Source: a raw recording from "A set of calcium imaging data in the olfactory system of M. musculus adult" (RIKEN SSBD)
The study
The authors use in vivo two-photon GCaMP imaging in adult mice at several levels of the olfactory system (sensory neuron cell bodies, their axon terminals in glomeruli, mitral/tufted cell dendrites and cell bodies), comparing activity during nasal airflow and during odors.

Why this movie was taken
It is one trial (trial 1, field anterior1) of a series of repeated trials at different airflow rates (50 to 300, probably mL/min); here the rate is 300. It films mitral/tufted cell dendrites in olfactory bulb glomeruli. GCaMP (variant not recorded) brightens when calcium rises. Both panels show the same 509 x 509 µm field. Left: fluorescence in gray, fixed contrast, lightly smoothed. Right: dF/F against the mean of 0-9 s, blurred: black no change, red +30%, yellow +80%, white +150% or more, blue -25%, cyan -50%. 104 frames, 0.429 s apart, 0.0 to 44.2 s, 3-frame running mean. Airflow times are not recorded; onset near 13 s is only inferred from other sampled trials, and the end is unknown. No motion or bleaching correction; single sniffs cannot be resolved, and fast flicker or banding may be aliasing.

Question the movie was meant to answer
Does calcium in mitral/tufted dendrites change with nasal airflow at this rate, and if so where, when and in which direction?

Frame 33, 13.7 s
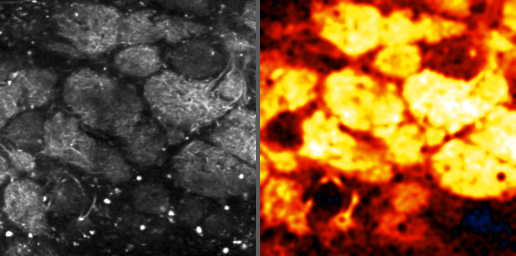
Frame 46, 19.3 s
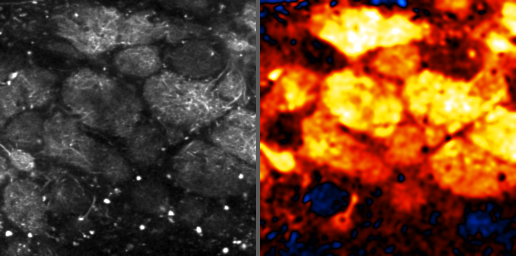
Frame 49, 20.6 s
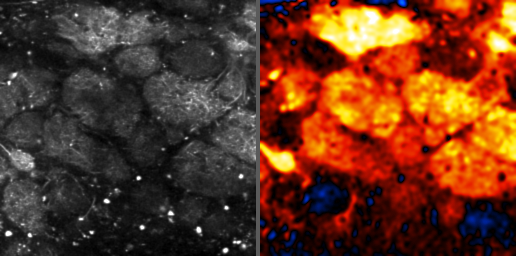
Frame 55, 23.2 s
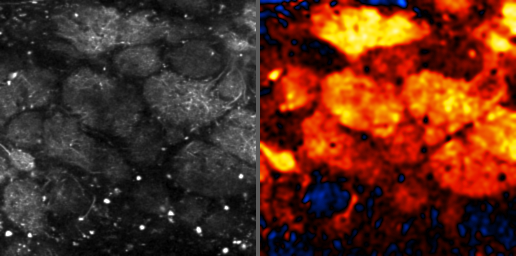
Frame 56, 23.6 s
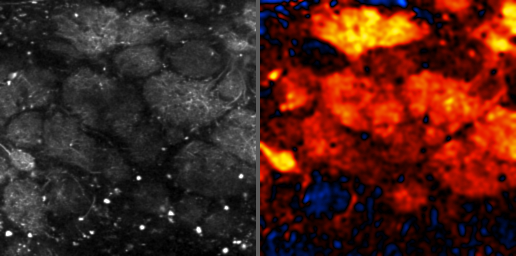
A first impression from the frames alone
Activity after the response forms a rough negative image of the response map. After the fall at 23.6-25 s, calcium is raised in glomeruli that were weak, nearly silent or suppressed during the drive, while the strongest responders sit at or slightly below baseline. This lasts more than 10 s, too long for GCaMP decay in glomeruli that had little signal to decay. The notes treat these rises one by one; the complementarity suggests a network-level after-effect, such as release from lateral inhibition or slow dopamine or GABA-B effects. The transiently active neighbour of the radiating-dendrite glomerulus stays low, as the rule predicts. The central dim-region glomerulus, which also had an ON response, is a partial exception.

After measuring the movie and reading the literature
Some glomeruli brighten when the airflow response ends
In one imaged patch of mouse olfactory bulb, three of 22 outlined glomeruli that stayed quiet or dimmed during strong nasal airflow brightened when the response ended, in all five movies at the two higher flow rates, while several other weakly responding glomeruli did not, so this is a small set of private late responses and not a negative image of the whole map.

The tests that would settle the cause cannot be run here: no recorded flow times, no sensory axon movie, no second field. The test of the first reader's main claim was run and came out against it. A negative image needs weak responders to be the late ones. Across 22 glomeruli and across tiles, plateau and late (27-33 s) signals are not significantly anticorrelated in any of six movies; the coefficients at rates 200-300 are uniformly but slightly negative. A later window reaches significance in two trials and fails in the others.

What remains is smaller and solid. When the strong glomeruli fall at 23.6-24 s, the edge and corner glomeruli step up, in 6 of 6 movies, beyond any comparable step elsewhere in their traces. The radiating-dendrite glomerulus does so in 5 of 6, failing at rate 50. The central dim glomerulus passes in only 2 of 6 and has no second rise at 200 or 50, so it may simply be a prolonged ON response; the faint area passes in 1 of 6. Three other weakly driven glomeruli stay flat at rate 300. The right panel, rendered separately, shows the same directions; drift and clipping are negligible. Percent sizes depend on the display black level and should not be taken as true dF/F.

The rate-50 movie is the informative contrast. The main response is below half by 15.9 s, yet the edge glomerulus stays at baseline until it steps up at 24.9 s, as at higher rates. Release from inhibition set by the visible mitral/tufted response would have come eight seconds sooner. I infer that airflow ends near 24 s and that this glomerulus responds to its end. Against this: it is one trial; the same glomerulus rises to +21% again near 39-41 s without a known event; the corner glomerulus is already raised at 17-23 s; and the radiating one rises at 19-23 s, as release from suppression would predict. Several time courses are mixed, and one network rule does not cover them.

Seen: repeatable late rises in three particular glomeruli of one field. Untested: whether flow offset causes them, and whether they start in the nose or the bulb. Suppression of mitral/tufted calcium is usually matched by reduced glutamate (PMC8059884), so a peripheral source is plausible. The nearest opened result is odor OFF responses in juxtaglomerular cells (PMC3578271); new here would be airflow, whole mitral/tufted glomeruli and the long duration. The likely source paper could not be read and may already plot it.

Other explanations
1. Map-wide after-image from release of M/T-driven lateral inhibition (about 10%). For: Corner and Radiating are suppressed and overshoot; Radiating rises early at rate 50 after drive collapses; slightly negative correlations at 200-300; Faint and Oval, below baseline at rate 50, recover at 24 s. Against: 0 of 6 significant main correlations; flat weak glomeruli; Edge is not suppressed and waits about 8 s after collapse at rate 50. Not excluded: inhibition driven by unseen glomeruli or by sensory input that outlasts the M/T signal.

2. Origin in sensory input (flow stop, pressure, humidity, temperature, leftover odor, or end of flow suppression), about 45% as the source; compatible with the best reading. For: PMC8059884 reports M/T suppression nearly always matched in glutamate. Untested here.

3. Local rebound or circuit state in particular glomeruli, about 45% as the source. For: Corner and Radiating swing from -12 and -9% to positive. Against: Edge shows no dip; >10 s is long for membrane rebound (general knowledge). Untested.

4. Prolonged ON response: likely for central dim, especially at 200 and 50; not for Edge, Corner, Radiating.

5. Slow GCaMP decay (<2%): Top falls 139 to 11% within 1.7 s.

6. Motion, bleaching, bleed or processing (about 3%): drift <=0.3 px, Edge ring falls 15-17 points while Edge rises at 200-300 (at rate 50 it rises 7), Corner ring rises 17-20, so Corner's border is uncertain.

7. Spontaneous events: not for six repeats, possible for the single rate-50 Edge rise.

8. Persistent single cells: explains bright processes in the right glomerulus (+32 to +43% vs +6 to +7% around them at 300), not whole glomeruli.

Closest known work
Nearest: PMC3578271 (opened in passages): OFF responses of juxtaglomerular neurons to odor offset, with latency tracking stimulus duration, plus inhibited cells. Same: a minority with offset-locked calcium rises. Left as new: whole M/T glomeruli, airflow instead of odor, >10 s duration, and the rate-50 dissociation in one glomerulus.

PMC6397952 (opened in passages): a subset of M/T cells prefers concentration decrements. Differs: odor, spikes, sniff timescale.

PMC8059884 (opened in passages): glomerulus-specific slow, prolonged and suppressive time courses in glutamate and M/T calcium. Differs: odor; no airflow-offset rise in the passages read.

PMC13116878 (opened in passages): basal glomerular activity depends on airflow; cites Iwata 2017 for airflow responses in about 50% (axons) and 80% (M/T dendrites) of glomeruli. No flow-offset response in the passages read.

PMC3027679 (opened in passages): nasal flow rate and rat M/T activity. Electrophysiology, no offset map in the passages read.

PMC11908152, PMC4219419 (opened): no match for offset or rebound.

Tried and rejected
Map-wide anticorrelation with ROIs, tiles and toroidal null: rejected; the same code finds +0.44 at rate 50. General undershoot of strong responders: rejected, mostly within about 4% of baseline. Central dim and Faint as repeatable risers: rejected by the step test (2 of 6 and 1 of 6). GCaMP decay, drift, bleed, display processing: rejected as main causes. M/T-driven release for Edge: disfavoured, by one rate-50 trial. Lowest-plateau rule: post hoc only.

